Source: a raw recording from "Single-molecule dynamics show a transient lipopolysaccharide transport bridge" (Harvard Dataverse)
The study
The authors label one subunit at a time of the LPS transport machine (LptA, B, C, D or E), which carries LPS from the inner to the outer membrane, and film single molecules by TIRF microscopy, which lights only the side of each cell next to the coverslip. The bacteria are inferred to be live Escherichia coli.

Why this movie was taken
It is one of many, collected to track labelled molecules under different conditions. Yellow to white is fluorescent LptA, the periplasmic subunit (dye unknown). Blue is cell bodies, from one inverted phase-contrast still taken about 17 s earlier and repeated in every frame; it cannot show change and may be offset. The cells carry arabinose-inducible LptC(G153R), a mutant with disrupted LptA binding; this is the control without arabinose. No stimulus. 150 frames, 0.10 s apart, 0 to 15.2 s, the start of a 41 s recording. Crop 30.7 µm wide, 0.080 µm per pixel, smoothed, static background subtracted, fixed contrast, brightest objects saturated, no bleach or drift correction. Spots can vanish by bleaching, blinking or leaving the lit zone; some may be dye on the glass.

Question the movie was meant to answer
How do labelled LptA spots behave over time when the mutant LptC is not induced?

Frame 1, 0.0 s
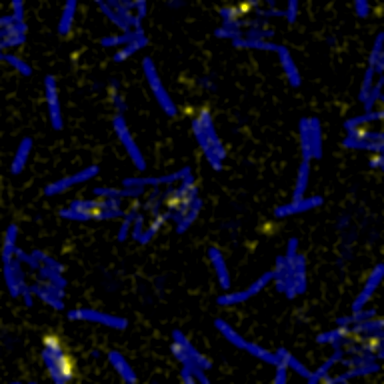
These are rod-shaped, probably live *E. coli*, whose outer membrane depends on a steady supply of LPS. Earlier work shows that LptB2FG extracts LPS from the inner membrane using ATP, then passes it through LptC and along periplasmic LptA to LptD/E, which inserts it at the cell surface (PMC9972910). The matching folds of LptC, LptA and LptD join end to end into a bridge. LptA is the soluble link: docked at both ends it should be nearly stationary, whereas free in the periplasm it should move far enough within 0.1 s to blur. How long a spot stays put therefore reports on bridge attachment. Without arabinose, little LptC(G153R) should be made, so normal LptC presumably holds LptA; this is the baseline for the mutant.

At the start, detectable LptA is sparse. Many cells show no distinct spot, while a few compact ones lie in or against cell clusters, as expected if single molecules are held in place, though one frame cannot show mobility. The brightest compact spot, in the top cluster, lies in a gap between cell outlines, and the outlines may be about 0.3 µm off, so its cell is uncertain. One cell carries a saturated, elongated signal along its side, more likely many labelled molecules or an abnormal cell than one bridge. Several spots lie outside any cell body, including one between neighbouring cells, and may be dye on the glass or cells displaced since the still.

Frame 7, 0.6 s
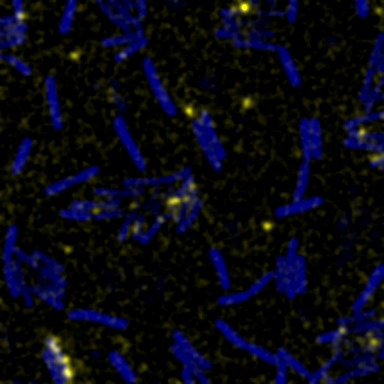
Some LptA is staying put far longer than free diffusion would allow, consistent with molecules docked in Lpt bridges. Compact spots in the top cluster, the central cluster and the cells at the right-hand edge hold their places for 0.6 s. A free periplasmic protein would probably wander several hundred nanometres or more in each 0.1 s frame. Immobility alone is not proof of docking, because spots outside the cell bodies, including the one between two neighbours, are equally still.

In the left part of the central cluster, one LptA spot stays bright to 0.3 s, then fades in place by 0.5 s without any visible track leading away. Bleaching or blinking is likely, but release into fast diffusion would look similar. Nearby, a streak along one cell shortens and weakens, perhaps a mobile LptA fraction. The heavily labelled cell dims overall and its bright patches shift along its length, supporting many molecules, some possibly mobile, rather than one bridge.

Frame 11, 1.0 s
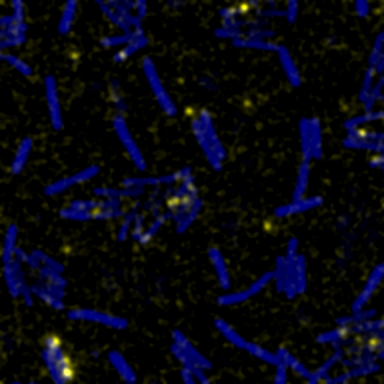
Two kinds of LptA behaviour now seem to coexist. LptA stays in place through 1.0 s in the top cluster, as a neighbouring pair in the central cluster, and in cells at the right-hand edge, extending the dwell expected if normal LptC and LptD hold it in a bridge. In the lower part of the central cluster, a fainter, blurred signal instead shifts by roughly 1 µm over 0.4 s toward a cell end. This is probably unbound or briefly bound LptA diffusing, although separate molecules appearing in turn could look the same.

One LptA spot in the top-left cluster is visible until 0.7 s and gone by 0.8 s, with no track leading away. An isolated spot outside the cells brightens and then dims without moving, so intensity loss alone cannot be read as release from a bridge. In the heavily labelled cell, LptA patches keep redistributing between its ends and flank, again fitting many molecules.

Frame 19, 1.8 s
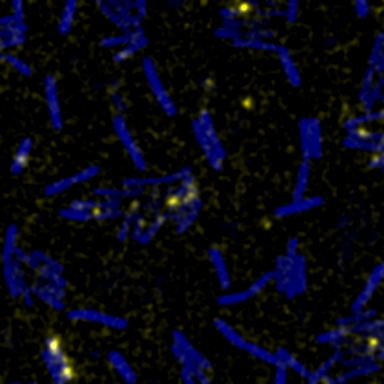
LptA at the most stable sites is still held in place at 1.8 s, in the top cluster, at the left of the central pair and in the lower-right cluster. A dwell of nearly 2 s is many frames longer than a freely diffusing periplasmic protein should stay put, as expected if normal LptC and LptD hold it in bridges. The right member of the central pair is less steady: it sharpens at 1.7 s, then gives way to a diffuse signal beside it at 1.8 s, perhaps a mobile LptA or overlapping molecules in crowded cells.

The spot between two neighbouring cells, present at 1.4 s, is gone at 1.5 s without moving. If it was dye on the glass, bleaching or blinking alone can end a spot abruptly, so dwell times here are lower limits on binding.

A short, previously dark cell at the left shows LptA only at 1.8 s: capture from the mobile pool, entry into the lit zone or dye recovery are all possible.

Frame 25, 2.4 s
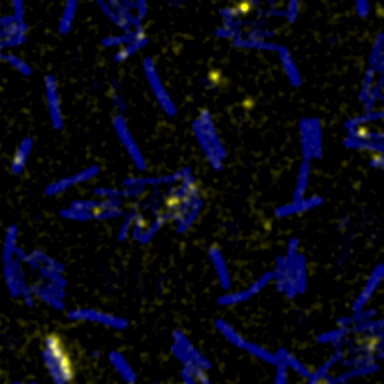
LptA arrives at a new site while other molecules stay held or keep moving, so both bound and mobile fractions persist. In the top-left cluster, a second LptA signal appears at the junction of two cells at 1.9 s and stays to 2.4 s beside one already held since the start, as capture by a free bridge would look, though dye recovery is possible. The left member of the central pair also stays put, though dimmer. These dwells fit bridges anchored by normal LptC and LptD, but docking itself is not visible. In the lower-right cluster, LptA weakens from 1.9 s and is only a diffuse patch at 2.4 s, through either release or partial bleaching.

In the short cell at the left, LptA is bright to 2.0 s, almost lost at 2.2 s and visible again by 2.4 s, slightly displaced. That suits a mobile molecule or blinking better than a stable bridge. In the heavily labelled cell, two end patches merge into a band along the flank, again implying many molecules, some mobile.

A bright spot appears abruptly outside the cells at 2.3 s, about 0.7 µm from an earlier faint one. It is probably dye landing or recovering on the glass, so sudden appearance alone does not show LptA capture.

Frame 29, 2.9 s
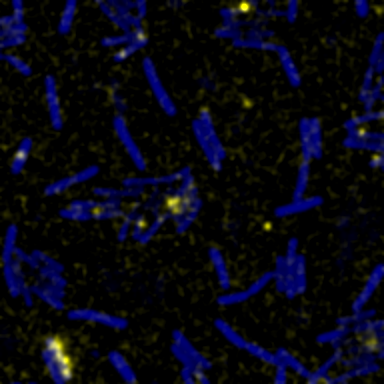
LptA is still held without shifting at both top-left sites and at the right-hand edge at 2.9 s, so the long-lived bound fraction persists, consistent with bridges anchored by normal LptC and LptD. The brighter top-cluster spot is just as still, but its place between cell outlines makes it weaker evidence. At the right-hand edge, LptA stays in place but dims, which points to dye fluctuation or the loss of one of several molecules rather than movement. At the brightest site in the central cluster, a second signal grows just beside the steady one by 2.9 s. Another LptA may be docking or passing there, but crowded, overlapping cells prevent a choice.

The short cell at the left again behaves differently: its LptA signal fades by 2.6 s, is lost at 2.7 s and returns by 2.9 s, roughly 0.5 µm along the cell. Repeated reappearance at new positions favours a mobile or only briefly captured LptA over one stable bridge, though several molecules could take turns.

The spot that appeared outside the cells at 2.3 s is gone by 2.7 s, and another flickers in place, strengthening the case for dye blinking or bleaching on the glass.

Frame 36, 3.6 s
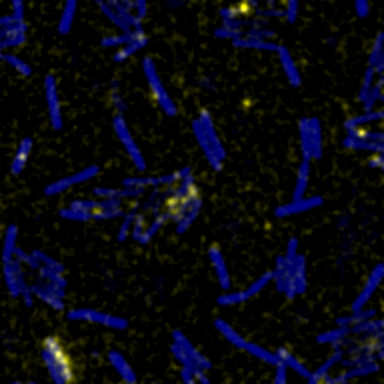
LptA is still held at the top-left and right-hand sites at 3.6 s without shifting, so the long-lived fraction expected from bridges on normal LptC and LptD persists. At the right-hand edge, LptA that had dimmed by 2.9 s is bright again at the same place, which favours dye or illumination fluctuation over the permanent loss of one molecule suggested earlier.

A previously dark cell above the central cluster shows a signal on its flank at 3.4 s. The signal peaks at 3.5 s and halves by 3.6 s with little movement. This could be a brief capture of LptA from the mobile pool, but blinking or a short pass through the lit zone fits too. Because it lies at the very edge of the cell, dye just outside is equally possible.

In the central cluster, LptA at the brightest site weakens by 3.5 s, while a site about 1.8 µm away at the cluster's edge, already lit, brightens by 3.6 s. That makes separate molecules likelier than one moving between them. Nearby, a spot fades, returns in place by 3.4 s and fades again, more like blinking than release and rebinding.

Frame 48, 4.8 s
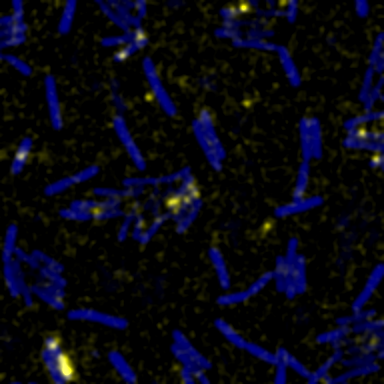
LptA in the short cell at the left stays at one mid-cell position in every frame to 4.8 s, so mobility is less favoured here than before: this is one sustained stop, or a fluctuating bound molecule. The top-left and right-hand sites and the brightest site in the central cluster also persist while fluctuating, extending the long dwells expected for bridges on normal LptC and LptD.

In the heavily labelled cell, LptA shifts from a band along the flank at 3.6 s to a bright patch nearer one end from 4.2 s, perhaps redistribution among many molecules. In the lower-left cluster, LptA is bright only at 4.5–4.6 s, either a brief stop or a blink.

The signal on the flank of the cell above the central cluster slides about 0.6 µm away from the cell between 3.6 and 4.1 s, then stays outside the outline. LptA confined to the periplasm could not leave the cell, so loosely adsorbed dye, or one dye fading as another brightens on the glass, is more likely than capture.

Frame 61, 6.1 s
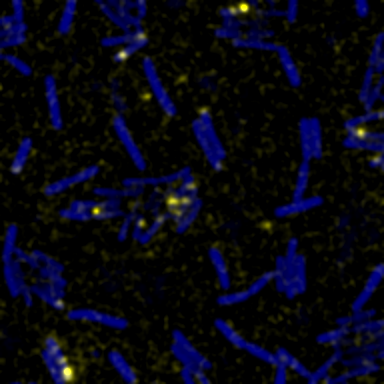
LptA in the short cell at the left breaks free of one site, spreads through the cell and stops at another. Its signal is compact at mid-cell to 5.2 s, broadens in both directions at 5.3 s, becomes a smear reaching toward one pole at 5.4 s, and is compact again about 1 µm away near that pole from 5.5 s, staying there, dimmer, to 6.1 s. The total light hardly changes while it smears, as expected for LptA released into diffusion rather than one dye going dark as another lights. Only about half the light reappears at the pole, so a second molecule, bleaching or loss from the lit zone may also be involved.

LptA at the top-left and right-hand sites is still held at 6.1 s, as expected for bridges on normal LptC and LptD. In the lower-left cluster, LptA at a cell end is visible at 5.0–5.3 s, lost at 5.5–5.7 s and back in place by 5.9 s, suggesting blinking or rebinding at one site.

The heavily labelled cell dims from 5.0 to 5.7 s, then a compact LptA patch brightens toward one end, probably redistribution plus bleaching. Outside the cells, one stationary spot disappears by 6.1 s and another flares briefly at 5.0 s, so dye alone can mimic release.

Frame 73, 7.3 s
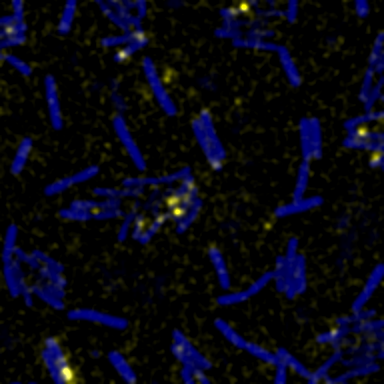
LptA appears to join a faintly lit site in the central cluster. Beside the brightest site, about 0.8 µm away, a faint blur more than doubles within one frame at 6.2 s and becomes a compact spot that holds its place to 7.3 s, brightening. Capture of mobile LptA by a free bridge site would explain this, since a neighbouring signal fades as it appears. No track links the two, so dye recovery or a separate molecule fits too. In a cell of the top-left cluster, LptA also appears at 6.6 s and stays put, weaker by 7.3 s, again either capture or dye recovery.

Other sites empty: the lower-left cell end loses its LptA by 6.7 s, and the short cell's signal flickers and is almost gone by 7.3 s. Left of the central cluster, LptA dims in place after 6.5 s. Release or bleaching could cause each loss.

The two earlier top-left sites still hold LptA at 7.3 s, consistent with stable bridges on normal LptC. The top-cluster spot is as steady, but it is saturated and could hide several molecules.

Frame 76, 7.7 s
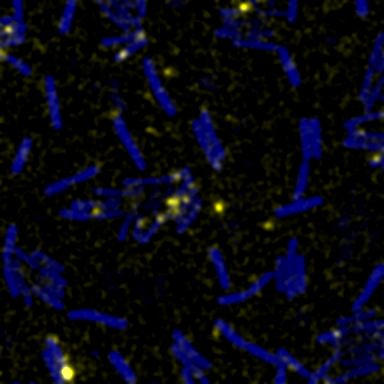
LptA at the recently brightened site in the central cluster lost most of its signal in a single step, after a dwell of about 1.3 s. The spot is compact and bright through 7.4 s, but by 7.5 s only a faint, elongated remnant lies there, much like the signal before it brightened. One LptA released from the bridge into fast diffusion fits, as does one dye bleaching while weaker neighbours remain. No track leads away, so this dwell is only a lower limit on binding. In another cell of the same cluster, LptA appears by 7.7 s.

At the right-hand edge, LptA at the upper site falls from 7.5 s to a weak remnant by 7.7 s without moving. It has dimmed and recovered before, so one of several dyes blinking is as plausible as undocking. The top-left sites still hold LptA at 7.7 s, keeping the long-lived fraction expected with normal LptC.

A spot appears at 7.5 s about 1.5 µm outside the central cluster and brightens in place. Although it coincides with the loss inside, LptA confined to the periplasm could not reach it, so dye on the glass is likelier.

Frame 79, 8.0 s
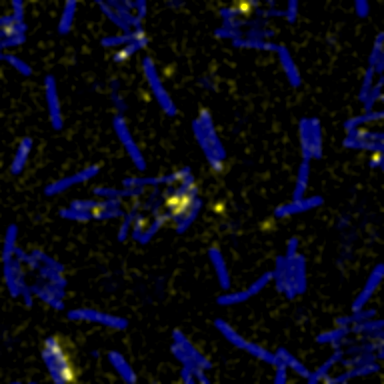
LptA in the heavily labelled cell lights up at a second place rather than emptying from the first. Most of its signal is packed near one end through 7.8 s; a separate patch about 1.8 µm away then strengthens at 7.9 and 8.0 s, while the end patch dims only slightly. Movement of some LptA along the cell could contribute, but the total light rises, so molecules entering the lit zone or dye recovery are at least as likely. This does not show that the end patch is unbound.

In the central cluster, LptA stays at the brightest site while a neighbouring signal about 1 µm away is faint at 7.8 s, compact at 7.9 s and a streak by 8.0 s. That suggests a brief stop by mobile LptA rather than lasting capture, though overlapping molecules could look the same.

At the right-hand edge, the lower site brightens in place, whereas the upper remains weak, and the top-left sites still hold LptA at 8.0 s. The bright spot outside the central cluster has not moved, as expected for dye on the glass.

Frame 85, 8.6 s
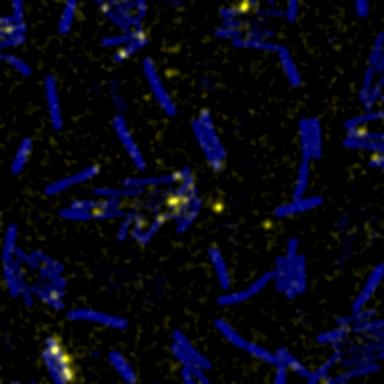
LptA in the central cluster shows the contrast between held and passing molecules again. The brightest site stays occupied through 8.6 s, while the neighbouring streak fades between 8.1 and 8.3 s and only weak signal remains. That fits a brief stop by mobile LptA, but bleaching could also end it. In the lower part of the cluster, a compact LptA signal is present by 8.5–8.6 s, too briefly to call capture.

At the right-hand edge, LptA returns at the upper site, brightest at 8.2 s, while the lower site dims in place from 8.4 s. At 8.3 s a second signal flashes about 0.7 µm away for a single frame as the first weakens, perhaps a passing molecule. Recovery at the original position makes the earlier loss look more like blinking than lasting undocking, although rebinding remains possible.

In the heavily labelled cell, the two LptA patches stay in place through 8.4 s and a third flares between them at 8.3 s. Several sites along the flank brightening separately fits many molecules; brightness fluctuation or cell rocking could contribute. The top-left sites hold LptA at 8.6 s.

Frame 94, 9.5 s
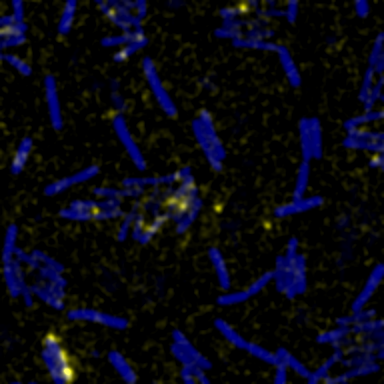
LptA in the central cluster now occupies two neighbouring sites. A second signal appears about 0.9 µm from the brightest site at 9.2 s, matches it by 9.4 s and is the brighter at 9.5 s, while the original dims but remains lit. Because both are lit together, a second LptA docking or passing nearby fits better than one molecule hopping. Lower in the cluster, three signals line up as a streak along a cell; the outer two stay still while the middle one shifts, suggesting a mobile molecule between held ones.

In the top-left cluster, LptA appears at a third site at 9.2 s and stays, a possible capture. The short cell at the left regains LptA by 9.2 s, drawn out along its lower half, closer to mobile or briefly held protein than to one fixed bridge. At the upper right-hand site, LptA flares at 8.8–8.9 s, then drops to a weak remnant at 9.0 s, and at the lower-left cell end it is lost by then. A stationary spot outside the cells disappears at 9.2 s, so bleaching or blinking could explain all three.

The top-cluster spot has not moved at 9.5 s, though it is dimmer.

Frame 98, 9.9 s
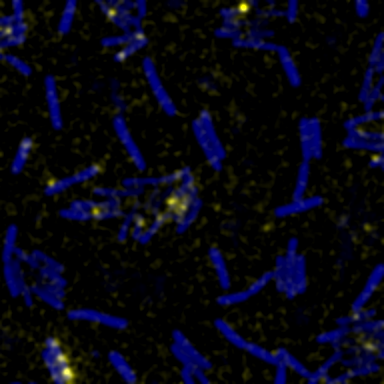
LptA stays at both neighbouring sites in the central cluster, with the original again the brighter at 9.9 s. Two occupied sites with fluctuating dyes, or rebinding, fit better than one hopping molecule. Lower in the cluster, a signal that had crept along a cell is compact at 9.6–9.7 s and then gone, while one about 0.8 µm away, dimly lit throughout, brightens by 9.9 s. These are therefore probably two molecules; the one that vanished may have been released or bleached.

In the short cell at the left, LptA shifts from the lower half to the opposite end by 9.9 s, again favouring mobile or briefly held protein. The nearby single cell shows signal at one pole from 9.7 s and at the other from 9.8 s. Both are present together, so one molecule did not simply cross.

The spot outside the central cluster, stationary since 7.5 s, drops abruptly at 9.7 s, as dye on glass can. The top-cluster spot brightens again in place, so its earlier dimming was not lasting release.

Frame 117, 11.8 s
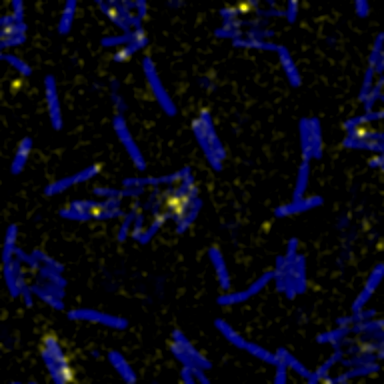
LptA makes a brief stop at the tip of the short cell at the left. A compact spot appears near one pole at 10.3 s, holds its place to 10.8 s and is gone by 11.0 s, a stop of about 0.6 s. In the lower-left cluster, LptA shows for one frame at 10.6 s, again at 10.9–11.0 s, and at 11.2–11.5 s about 0.5 µm away, before vanishing at 11.6 s. This suits a molecule pausing and moving on within a few tenths of a second, though blinking in overlapping cells is possible.

Other LptA stays put. The top-left sites and the site left of the central cluster fluctuate without shifting, as expected for bridges on normal LptC. In the central cluster, two or three neighbouring sites are lit together at 10.5 and 11.8 s, supporting several occupied sites over one hopping molecule. Lower in that cluster, a site lit for about 10 s goes dark at 11.4 s, by undocking or bleaching. The upper right-hand site brightens again at the same place by 11.5 s, like blinking or rebinding.

In the single cell, LptA is lost at one pole by 10.2 s but persists at the other, so the two signals end independently. The heavily labelled cell flares at its upper end at 11.1–11.2 s, then dims. A stationary spot appearing outside cells by 11.5 s is probably dye on glass.

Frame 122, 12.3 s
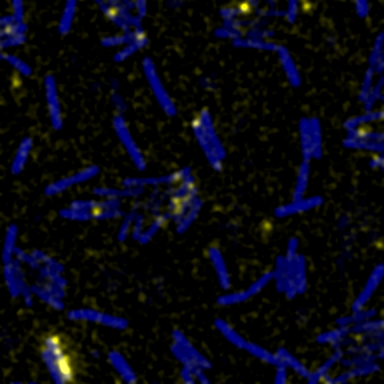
LptA in the heavily labelled cell comes into view in bulk rather than one molecule at a time. Its signal is dim at 12.0 s, apart from a spot on the flank, then grows each frame until the flank and upper end are saturated at 12.3 s. New protein could not be made and labelled that fast, and several other sites dim meanwhile, so a change in overall illumination is unlikely. The cell rocking deeper into the lit zone is most plausible, which weakens the earlier reading of its shifts as redistribution.

In the paired cells above the central cluster, LptA goes from diffuse at 11.8 s to a compact spot at one end by 11.9 s, held to 12.3 s: capture or dye recovery. In the central cluster, the brightest site breaks into several weaker signals, fitting several molecules.

Long stays end too. In the top-left cluster, LptA held at one cell end since the start goes dark at 12.3 s in a single step. The single cell's remaining polar LptA, held for about 2.6 s, disappears in the same frame, while a spot on the glass also dims, so bleaching remains as likely as release.

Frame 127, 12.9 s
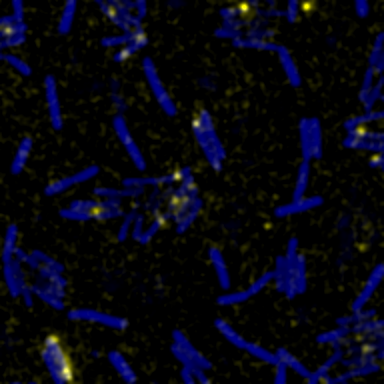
The heavily labelled cell loses its surge of LptA signal almost as fast as it gained it. The saturated flank weakens from 12.4 s while the upper end stays bright to 12.6 s, and by 12.9 s only a dimmer band remains. Other sites do not dim in step, so this reversal suits the cell tilting out of the lit zone, although bleaching and movement among many molecules could contribute.

LptA elsewhere shows both long and short stays. In the paired cells above the central cluster, it has held the same end for 1 s, strengthening capture over a passing molecule. At one cell end in the lower-right cluster, it is visible only at 12.5–12.6 s, a brief stop or a blink. In the top-left cluster, the end that had gone dark is lit again in place by 12.9 s, so that loss looks like blinking or rebinding. Both right-hand sites brighten again near their earlier positions. Spots outside the cells also appear and vanish, so these short appearances cannot be taken as binding times.

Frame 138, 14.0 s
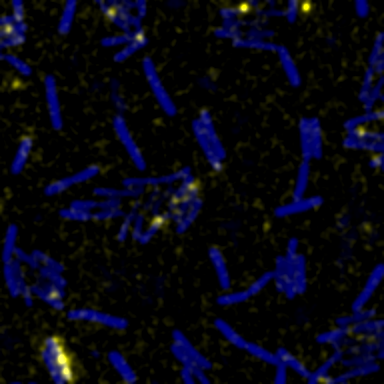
LptA in the paired cells above the central cluster gives up its long-held end. It stays there through 13.7 s, is weak at 13.8 s and is gone by 14.0 s, a visible dwell of about 1.8 s. A second signal strengthens at the opposite end by 13.5 s and persists. Because both ends are lit together, this looks like two molecules rather than one crossing. The loss could be undocking or bleaching.

Left of the central cluster, a long-lived LptA signal vanishes between 13.1 and 13.3 s. A weak signal about 0.7 µm away at 13.4–13.5 s could be the released molecule pausing, or another. In the lower-left cluster, LptA appears by 13.4 s and stays to 14.0 s, a possible capture.

One cell end in the top-left cluster loses LptA at 13.3 s, regains it by 13.5 s and loses it again by 13.9 s. A spot outside the cells also dims and recovers, so blinking is likely there too. A second top-left site, at the junction of two cells, still holds LptA.

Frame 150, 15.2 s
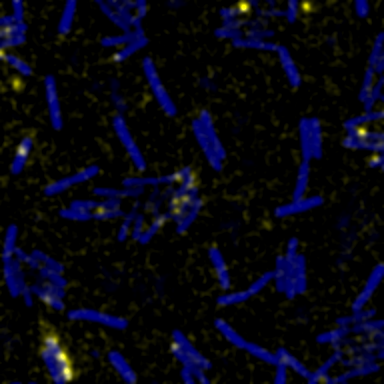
LptA appears to be captured at fresh sites. Left of the central cluster, a drawn-out signal at 14.2 s condenses into a compact spot by 14.3 s and holds to 15.2 s, fitting a mobile molecule docking about 0.4 µm from where another vanished at 13.3 s. In a cell below the central cluster, LptA also appears by 14.4 s and stays, though dye recovery is possible.

Stays end elsewhere. The lower-left LptA fades between 14.6 and 15.0 s after about 1.4 s, and the paired cells' remaining LptA vanishes after 15.0 s. In the top-left cluster, the junction site loses its LptA by 15.2 s after about 13 s and another site empties with it, while one signal appears about 2.5 µm from the junction, near the end occupied earlier. Release and fast diffusion could explain this, but so could separate molecules.

The top-cluster spot persists to 15.2 s without fading, but it lies in a gap between outlines, and a spot almost as bright has sat outside the neighbouring cell since 12.1 s. Adsorbed dye, or several dyes together, is as likely there as a bridge. The uninduced baseline therefore mixes long and brief stays, with bleaching limiting both.

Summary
LptA is the soluble middle link of a bridge that carries LPS from LptC in the inner membrane to LptD in the outer membrane. Docked LptA should stay nearly still, while free LptA should move or blur within a frame. Over 15.2 s, labelled LptA was sparse but about ten times denser within cells than on bare glass, and showed both behaviours. In the top-left cluster, LptA held one site from 1.9 to 15.1 s and another from the start to 12.2 s; one left of the central cluster lasted until about 13.2 s. Signals at the right-hand edge kept their positions but faded and recovered. Shorter stays included about 1.3 s in the central cluster (6.2–7.4 s) and about 1.8 s in the paired cells above it (11.9–13.7 s). In the short cell at the left, LptA left mid-cell, smeared along the cell for about 0.2 s and stopped near a pole (5.2–5.5 s), the clearest sign of release and recapture. The brightest compact spot, in a gap of the top cluster, persisted without fading and may be adsorbed dye. One heavily labelled cell surged at 12.3 s and dimmed by 12.9 s, probably by tilting. Overall, no progressive change was evident.

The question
This movie answers partly. Without induction, some LptA spots stay in place for many seconds (top-left cluster, 1.9–15.1 s; right-hand edge, 0.0 and 15.2 s; left of the central cluster, 0.0–13.1 s), while others last about a second or less, or shift (short cell, 5.2–5.5 s). That fits a mixture of bridge-held and mobile LptA. It does not give binding times. Spots outside cells are just as still and last as long: of those seen for at least 0.3 s, about half outside cells and 40% inside reached 1 s. Dwell alone therefore cannot separate docking from dye on the glass, and bleaching and blinking shorten stays. Freely diffusing LptA may be too blurred to count. Without the induced movie, no effect of LptC(G153R) can be judged.

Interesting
1. One cell carries far more LptA signal than its neighbours throughout. It could overexpress LptA, have a damaged envelope that admits dye, or simply have dye stuck to its surface. The difference is clear; the cause is not. A viability stain, a dye-only control and photobleaching recovery would separate these.

2. LptA signal returns repeatedly to the same places at the right-hand edge and in the central cluster, where several neighbouring sites are lit together at 15.2 s. Bridges could be grouped or reused by successive molecules, but blinking and overlapping cells explain this equally well. Confidence is low. Two-colour imaging of LptA with LptD in isolated cells, with fixed cells as a blinking control, would test it.

3. Several LptA signals lie near cell ends, including both poles of one single cell at 9.9 s. This might mean polar trapping or polar bridges, or just chance and TIRF geometry. Confidence is low. Position maps from many cells, compared with a freely diffusing periplasmic protein, would show whether poles are truly enriched.

